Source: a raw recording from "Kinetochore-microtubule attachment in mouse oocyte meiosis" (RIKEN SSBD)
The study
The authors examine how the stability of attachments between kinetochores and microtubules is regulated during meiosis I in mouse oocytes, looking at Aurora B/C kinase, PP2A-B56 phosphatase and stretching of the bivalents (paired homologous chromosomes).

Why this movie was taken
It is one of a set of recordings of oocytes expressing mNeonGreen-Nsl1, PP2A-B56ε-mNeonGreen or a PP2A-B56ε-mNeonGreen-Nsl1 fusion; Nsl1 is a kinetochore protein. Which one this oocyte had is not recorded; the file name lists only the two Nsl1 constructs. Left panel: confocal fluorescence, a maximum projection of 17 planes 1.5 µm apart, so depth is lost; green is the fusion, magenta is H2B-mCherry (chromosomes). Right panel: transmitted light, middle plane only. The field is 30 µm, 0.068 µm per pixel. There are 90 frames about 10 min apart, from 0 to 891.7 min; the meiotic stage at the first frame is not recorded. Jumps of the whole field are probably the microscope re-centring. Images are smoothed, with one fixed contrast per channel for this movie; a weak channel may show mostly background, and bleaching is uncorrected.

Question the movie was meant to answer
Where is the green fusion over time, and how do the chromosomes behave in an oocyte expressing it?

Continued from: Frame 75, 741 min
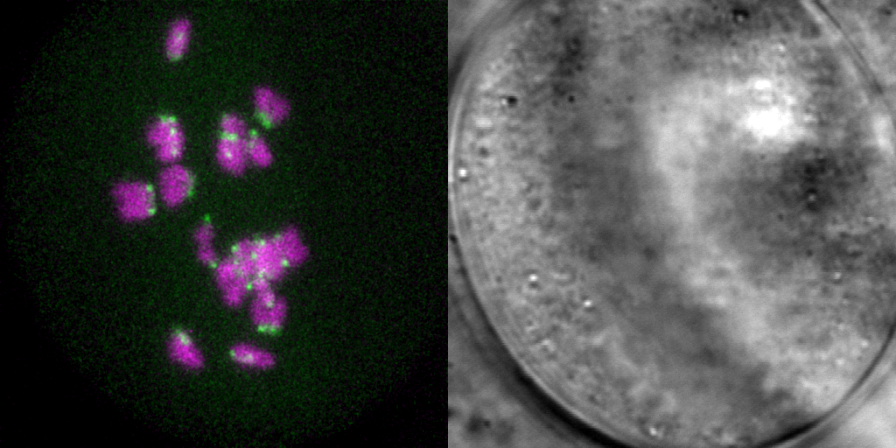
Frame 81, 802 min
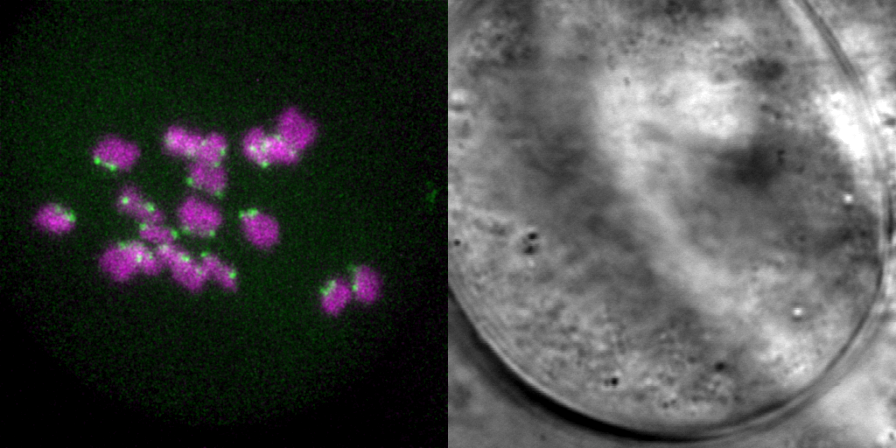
The chromosomes remain condensed in a prometaphase II-like state, about 7.5 hours after the presumed anaphase I, and continue to be reorganised without forming a plate. By 761 min the 741 min cluster has drawn out into a chain running lengthwise and partly out of view, with many slim chromosomes roughly parallel. That order is lost by 771 min, when the chain splits, and within another 10 min the array lies mainly across the cell, where it stays about 20 µm wide. The splitting and new neighbours suggest movement inside the cell, with or without rolling. Probably weakly organised microtubules or cytoplasmic flow turn the array without holding it.

From 781 to 802 min some chromosomes gather centrally, while a pair moves out of the arc and remains apart. Most fusion puncta still lie along one end or edge. A small, slim chromosome shows puncta near both ends at 792 and 802 min, only about 2 µm apart; transient sister tension or two overlapping chromatids could explain this. No wider sister separation follows.

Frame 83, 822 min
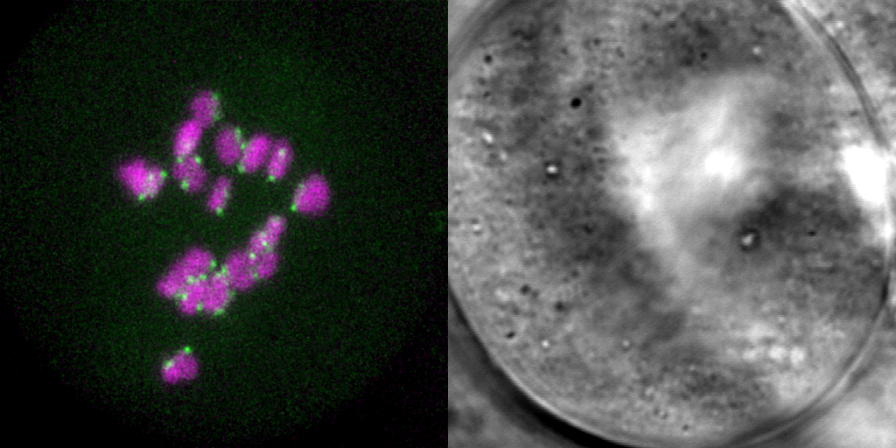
The chromosomes remain condensed and unaligned in a prometaphase II-like state, and the array turns again. The band lying across the cell at 802 min becomes, by 812, an upper chain and a lower cluster joined by a loose arc. By 822 it runs mainly lengthwise over about 20 µm, with a tight cluster below, a row of slim, roughly parallel chromosomes above and one chromosome left beyond the cluster. The regrouping suggests movement within the cell, but rolling inside the nearly fixed, rounded outline cannot be excluded.

At 822 several chromosomes point their paired fusion puncta toward the clear centre; the outlier's face the cluster, whose own puncta are largely internal. Cytoplasmic flow alone would not readily orient kinetochores this way, so microtubules probably pull many sister pairs toward shared, poorly separated foci, though microtubules are unlabelled. A few chromosomes point elsewhere. Sister kinetochores show no sustained opposing pull, and no separated chromatid sets appear.

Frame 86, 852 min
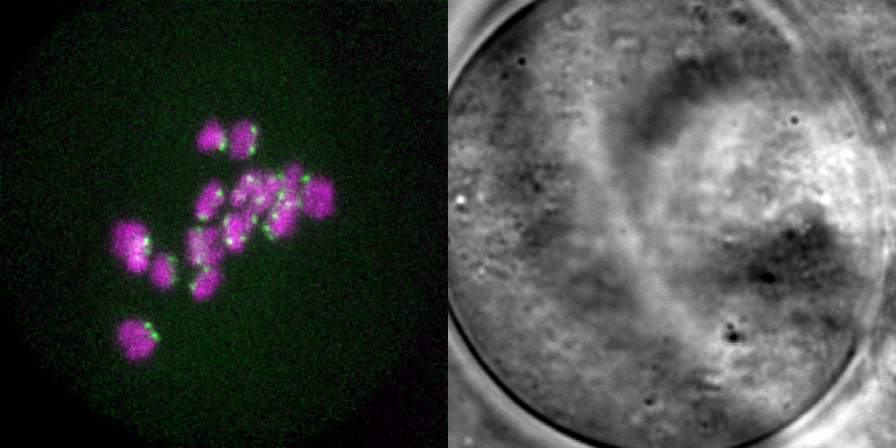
The chromosomes remain condensed and unaligned in a prometaphase II-like state, about 8.5 hours after the presumed anaphase I, and tighten again without forming a plate. By 832 min the clear centre closes as many slim chromosomes pack in with a shared slant, while stragglers at both ends stretch the array to at least 23 µm. That slant is partly lost by 842 min. By 852 min most chromosomes form a crooked band about 13 µm long, with a pair and a small group outside it, and the whole array spans about 16 µm. Internal rearrangement is likely, although rolling of the rounded cell cannot be excluded.

Fusion puncta still pair along one edge or end. The lower outliers point theirs toward the band, but one of the upper pair points its kinetochores away from its partner and not clearly toward the band. The shared inward pull inferred at 822 min is therefore at best partial and short-lived, as weakly organised microtubules might produce. Puncta up to about 2 µm apart on individual chromosomes fit sisters seen face-on; no shared tension axis or sister separation appears.

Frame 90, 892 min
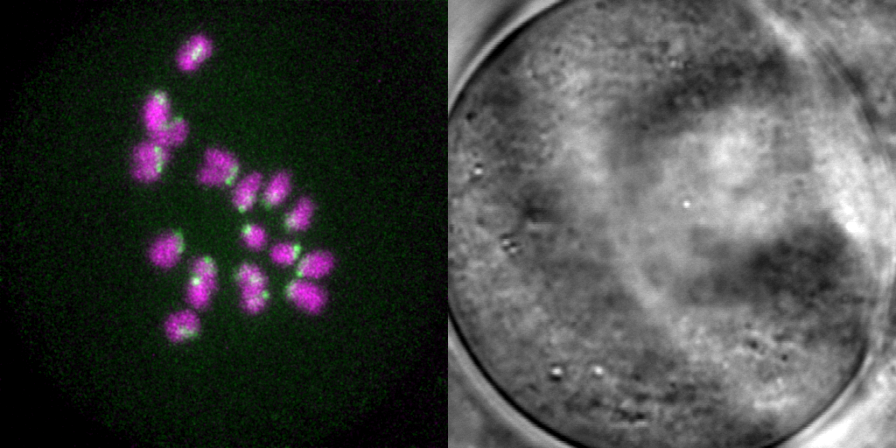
The chromosomes end the recording condensed and unaligned in a prometaphase II-like state, about 9 hours after the presumed anaphase I, and are still rearranging. The crooked band opens by 862 min into an incomplete ring about 17 µm across, and by 872 it splits into groups on either side of a clear zone. At 882 two tight clusters form, joined by a few slim chromosomes, with one chromosome stranded beyond each end. By 892 the clusters have loosened into an open array about 20 µm long. Weakly focused microtubules probably gather chromosomes locally without holding them; facing rows of kinetochores in the lower cluster at 882 support this, but the rows do not last.

The fusion remains in kinetochore puncta, mostly paired along one end or edge, without obvious accumulation on arms. Two neighbouring slim chromosomes carry puncta about 1.6 µm apart along their length at 882, but no common axis persists. Sister biorientation and separation remain unsupported, and this pattern cannot distinguish the two Nsl1 constructs.

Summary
Meiosis I depends on microtubules pulling homologous kinetochores toward opposite poles. The oocyte starts in prophase I arrest (0 min), and its nuclear envelope breaks down at about 20–30 min, just after the fusion floods the nucleus. Bivalents become distinct by 70 min, spread into a prometaphase ring by about 120, and largely biorient by 190–260 without forming one tight plate. The array then turns until it is seen end-on (301–331), so tension becomes hard to judge.

Anaphase I very probably begins at 331–341: the chromosomes change form and the projected H2B-mCherry signal halves by 351, as one set leaves the imaged depth. The oocyte's set packs into a telophase-like bar by 381–401 and reopens in a prometaphase II-like state by 471. From about 481 the view recentres on the other set, probably in the first polar body, and by 531 the oocyte's chromosomes are almost out of view. The polar-body set stays condensed and regroups until 892 without a plate. This cell is about 24–30 µm wide, which excludes a nearly equal division. Control polar bodies are about 41–43% as wide as the oocyte (PMC7341875), so it need not be unusually large; its full length is not seen.

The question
The movie answers partly. Localisation is clear: the fusion marks faint probable centromere foci at 0 min, then kinetochore puncta on bivalents (70–331). These brighten about two and a half times from 70 to 331 min, near the top of the display range. At anaphase they drop, to less than a fifth by 391–401, although H2B-mCherry stays bright. They return in both sets by 471 and stay steady in the polar body from about 581 to 892, mostly as pairs along one end or edge. No lasting arm accumulation appears.

Chromosome behaviour is clear through biorientation (190–260), and anaphase is well supported although both sets are not seen together until 441. Later unaligned chromosomes (531, 741, 892) probably belong to the polar body and should not be scored as oocyte meiosis II failure; the oocyte's own meiosis II is not recorded after about 531. The construct's effect on attachment stability cannot be judged: its identity, microtubules and a labelled control are missing.

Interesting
1. Polar-body chromosomes keep regrouping for about seven hours without stable sister biorientation. Two other oocytes of the dataset show similarly scattered polar-body chromosomes, so this is not peculiar to this cell. Inward-facing kinetochores at 822 min suggest some microtubule pulling. Confidence: high for reorganisation, low for cause. Test: image microtubules in both cells, with and without nocodazole.

2. The fusion leaves kinetochores at anaphase I and reloads for meiosis II, so its binding follows the cell cycle. A fusion anchored by Nsl1 would lose its tethered phosphatase in that window if this is the B56ε construct. Anaphase begins just over five hours after envelope breakdown, near the early end of the five to seven hours seen in three other oocytes. Confidence: high for the loss and return, low for what it means. Test: compare labelled constructs with Mis12-complex staining, cyclin B1 or securin reporters, and Mad2.

3. Fusion-channel clumps appear among the anaphase chromosomes at 351 min; a crescent follows beside the egg–polar body contact from 381 and is seen as a ring about 6 by 5 µm at 541–551. Another oocyte shows clumps and then a ring at the same stage, and mouse oocytes form a ring-shaped midbody that can persist into metaphase II (PMC10654508), so midzone and midbody are the likeliest identities. Confidence: moderate to high for midbody, low for why the fusion is there. Test: co-label MKLP1, and check uninjected oocytes for autofluorescence.

